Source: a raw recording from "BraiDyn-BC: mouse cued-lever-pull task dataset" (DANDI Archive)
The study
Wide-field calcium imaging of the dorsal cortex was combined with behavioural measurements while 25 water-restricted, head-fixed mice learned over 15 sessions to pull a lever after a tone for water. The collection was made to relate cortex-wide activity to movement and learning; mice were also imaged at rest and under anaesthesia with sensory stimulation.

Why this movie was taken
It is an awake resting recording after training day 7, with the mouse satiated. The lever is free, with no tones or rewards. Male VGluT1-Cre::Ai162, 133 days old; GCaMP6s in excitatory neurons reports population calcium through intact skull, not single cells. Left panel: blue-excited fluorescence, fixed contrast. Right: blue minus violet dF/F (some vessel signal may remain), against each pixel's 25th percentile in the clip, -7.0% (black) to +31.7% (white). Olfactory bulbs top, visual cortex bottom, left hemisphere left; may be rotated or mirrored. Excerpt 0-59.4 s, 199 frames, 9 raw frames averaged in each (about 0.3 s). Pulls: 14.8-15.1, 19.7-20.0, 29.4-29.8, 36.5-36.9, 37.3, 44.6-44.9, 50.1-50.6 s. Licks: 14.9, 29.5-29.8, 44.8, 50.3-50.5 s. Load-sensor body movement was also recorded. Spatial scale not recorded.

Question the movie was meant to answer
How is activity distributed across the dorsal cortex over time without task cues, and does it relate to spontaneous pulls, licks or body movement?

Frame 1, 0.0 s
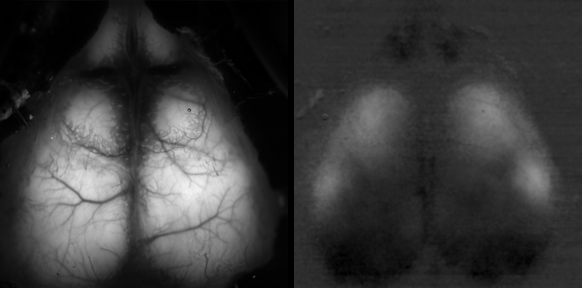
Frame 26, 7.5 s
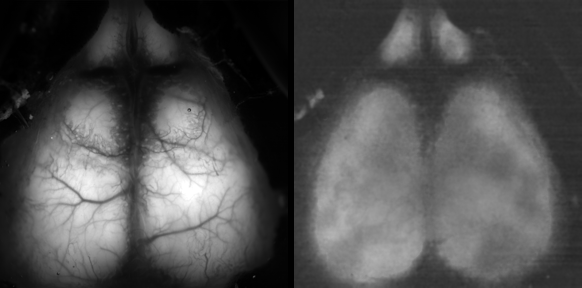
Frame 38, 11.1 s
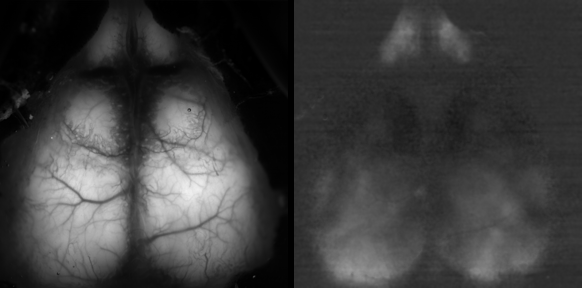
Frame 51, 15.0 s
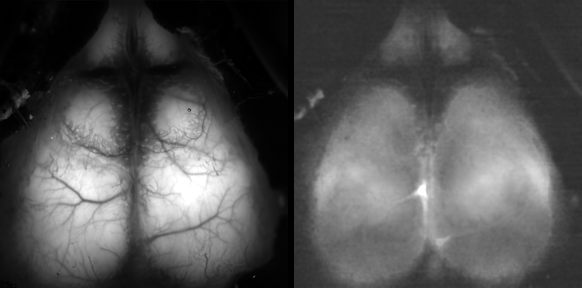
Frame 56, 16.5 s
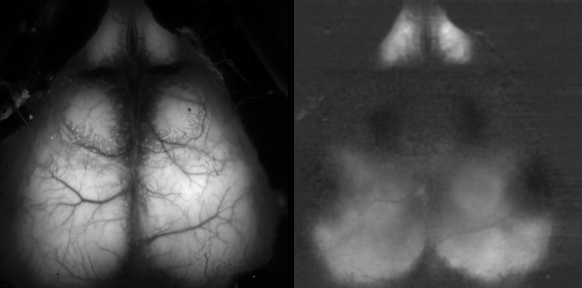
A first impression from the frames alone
A medial retrosplenial-like domain joins the frontal state and drops out of the posterior state. A paired, sharply bounded medial domain is brighter than lateral visual cortex when frontal cortex is active (18.6, 19.8, 36.6 s) and also in the weak state at 40.5 s. The same domain forms a dark teardrop between brighter lateral areas during the posterior wind-down (16.5, 25.2, 31.5, 38.7-39.0, 46.2 s). The posterior cortex therefore seems to contain two territories with partly opposite timing. In other rodent work, retrosplenial and medial frontal areas are often grouped in a default-mode-like network, so this may be its expression within single movement cycles; that link is inference.

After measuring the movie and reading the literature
Midline patch is separate, not part of front
In a resting mouse, a paired patch of cortex beside the rear midline behaves differently from visual cortex, but in this clip it mainly rises with the other rear and limb areas, and how strongly it seems to drop out depends on how blood flow is corrected.

The first reader saw a paired medial domain in posterior cortex, probably retrosplenial (RSC), that sided with frontal cortex and dropped out of the posterior state. The domain is real; the frontal alliance is not supported here, and the size of the drop depends on blood-flow correction.

First, what went against the claim. The violet regression used by the authors, applied to traces I rebuilt, cuts the posterior RSC-V1 difference from -6.3 to -1.5. RSC follows limb (r = 0.91) and V1 (0.81), hardly M2 (0.25). In the most frontal fifth of frames it is above its own mean in only 12%.

What stands: RSC minus V1 has the described sign in 10 of 10 frames, also in blue alone. The sign of the state contrast repeats in 5 of 5 other movies (three other mice, two sessions of the same mouse) and survives a change of baseline. A paired patch remains after V1, limb and sinus are regressed out in all six. A simple sinus artefact is unlikely.

The best explanation is a separate area with an intermediate signal. It looks bright in frontal frames because V1 is at its lowest. It looks dark in the wind-down because it is weaker than V1 and, here, falls sooner: in 9 bursts it fell before V1 in 7, with 1 tie, 1 undefined and none later. This must not be generalised. The other five movies give 32 earlier, 11 later and 8 tied, and one mouse shows no tendency. RSC does not fall before limb cortex (1 earlier, 5 later), so its darkness there needs another cause, such as amplitude or the violet term.

The frontal reading keeps some life. In this clip RSC-M2 coupling vanishes when V1 and limb at nearby times are included (0.07 to -0.04), and the same test easily finds M2 left-right coupling (0.98). In the other movies RSC coupling to adjacent medial frontal cortex survives in 5 of 5, and to M2 in 3 of 5. Scatter, motion and vessels along the midline could do this; I give about 20%.

Averaging limits timing to 0.3 s but would not create the domain. Identity as RSC is by position only. Movement or arousal as cause is inferred; no pupil trace was available.

The source paper already says that secondary motor cortex recovers quickly after a pull, while bulb, RSPagl and V1 share a pupil-like time course. That places RSC with the posterior group. Locomotion work finds RSC-visual coupling at movement start (PMC10120783). What is left as new is small: the contrast within the posterior group at rest, not found in the passages I read, and its sensitivity to correction.

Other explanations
Frontal or medial-frontal coupling, the default-mode-like reading: about 20% for a real shared part.
For: zero-lag partial r RSC-M2 given V1+limb is 0.28-0.74 and above the shift null in 6 of 6, though barely in other3; RSC-mf 0.56-0.86. With V1 and limb lagged +-1.2 s, RSC-mf stays above null in 5 of 5 other movies (0.44-0.74) and RSC-M2 in 3 of 5 (other2 0.29, only just; other4 0.38; other5 0.32). Here RSC-mf is above null at +-0.3 and +-0.6 s (0.33, 0.27), inside it at +-1.2 s (0.22). RSC is higher in high-M2 than low-M2 frames in 6 of 6. Against: in this clip RSC-M2 is 0.07, 0.02, -0.04 at the three lag widths, while the same test finds M2 left-right 0.98 and M2-mf 0.57-0.63; authors' style partials are about 0 in 3 of 6 (main, other3, other4). mf is a close midline strip, so scatter and midline motion are not excluded. 'Default mode' itself was not tested.

Blood-flow correction creates most of the teardrop in this clip: about 15%.
For: violet supplies about 40% of posterior RSC-V1 and all of RSC-limb (blue 0.0); authors' style regression cuts posterior RSC-V1 to -1.5. Against: blue alone has the sign in 10 of 10 frames; regression also removes real activity that drives blood flow; other2, other3 and other5 keep -4.8 to -5.7. Violet was rebuilt from 8-bit panels.

Sinus or large vein: about 5%.
Against: two lobes away from the sinus, surviving sinus regression. For: adding every violet trace plus sinus takes RSC-M2 and RSC-mf to -0.06 and 0.10, and the sinus shows sharp violet transients at pulls that suggest motion.

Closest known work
Nearest opened: PMC12307678, same data. Same: RSPagl timed with VISp and OB while MOs recovers quickly. Differs: one task session, no RSC-V1 split. Left as new: the spatial contrast at rest and its dependence on correction, both modest.

PMC10120783 (opened, passages): wide-field calcium in locomotion; significant retrosplenial increases only with visual nodes at starting, and an M2-Rs increase in motorized versus spontaneous steady states. Differs: walking, connectivity not decay. It notes disagreement with West 2022 (PMC9201596; attempted, not available).

PMC5883328 (opened, passages): arousal affects V1, motor and barrel cortex with different time courses. Differs: voltage signal; RSC not in passages returned.

PMC11116703 (opened, passages): group ICA separates retrosplenial components. Differs: anaesthesia depth.

PMC5328594 (opened, passages): wide-field spontaneous maps including retrosplenial area; no matching timing result in passages.

PMC8608657 (opened, passages): haemodynamic artefact removal in wide-field imaging; method only.

PMC3220684 and PMC13313688 (abstracts only): rodent default-mode-like network; RSC in a context task.

PMC8150331 (attempted, not available).

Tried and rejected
- Opposite RSC and V1 timing: rejected, r 0.81, peak lag about 0.3 s.
- Early decay as the general cause: narrowed after a check. It fits this clip against V1, fails against limb, and is mixed in other mice.
- Zero-lag partials as proof of M2 coupling: not robust in this clip.
- Pure sinus artefact: rejected by two-lobed map and blue-only signs.
- Region placement: signs survive 60 jittered placements.
- State defined with V1: cross-hemisphere split keeps signs in 6 of 6, but hemispheres are nearly identical, so this removes only pixel noise.
- Baseline choice: RSC-V1 sign holds for four baselines in 6 of 6; RSC-limb in frontal frames changes sign with baseline in other3, other4 and other6.
- Averaging and excerpt: 9-frame averaging limits timing to 0.3 s but cannot make a paired spatial domain; one 59.4 s excerpt per movie. No identical successive frames; 0.2% of pixels black and 0.02% white, with M2 clipping at -7% in some troughs.
- Not run: atlas registration, pupil or continuous load-sensor regression (data not available).

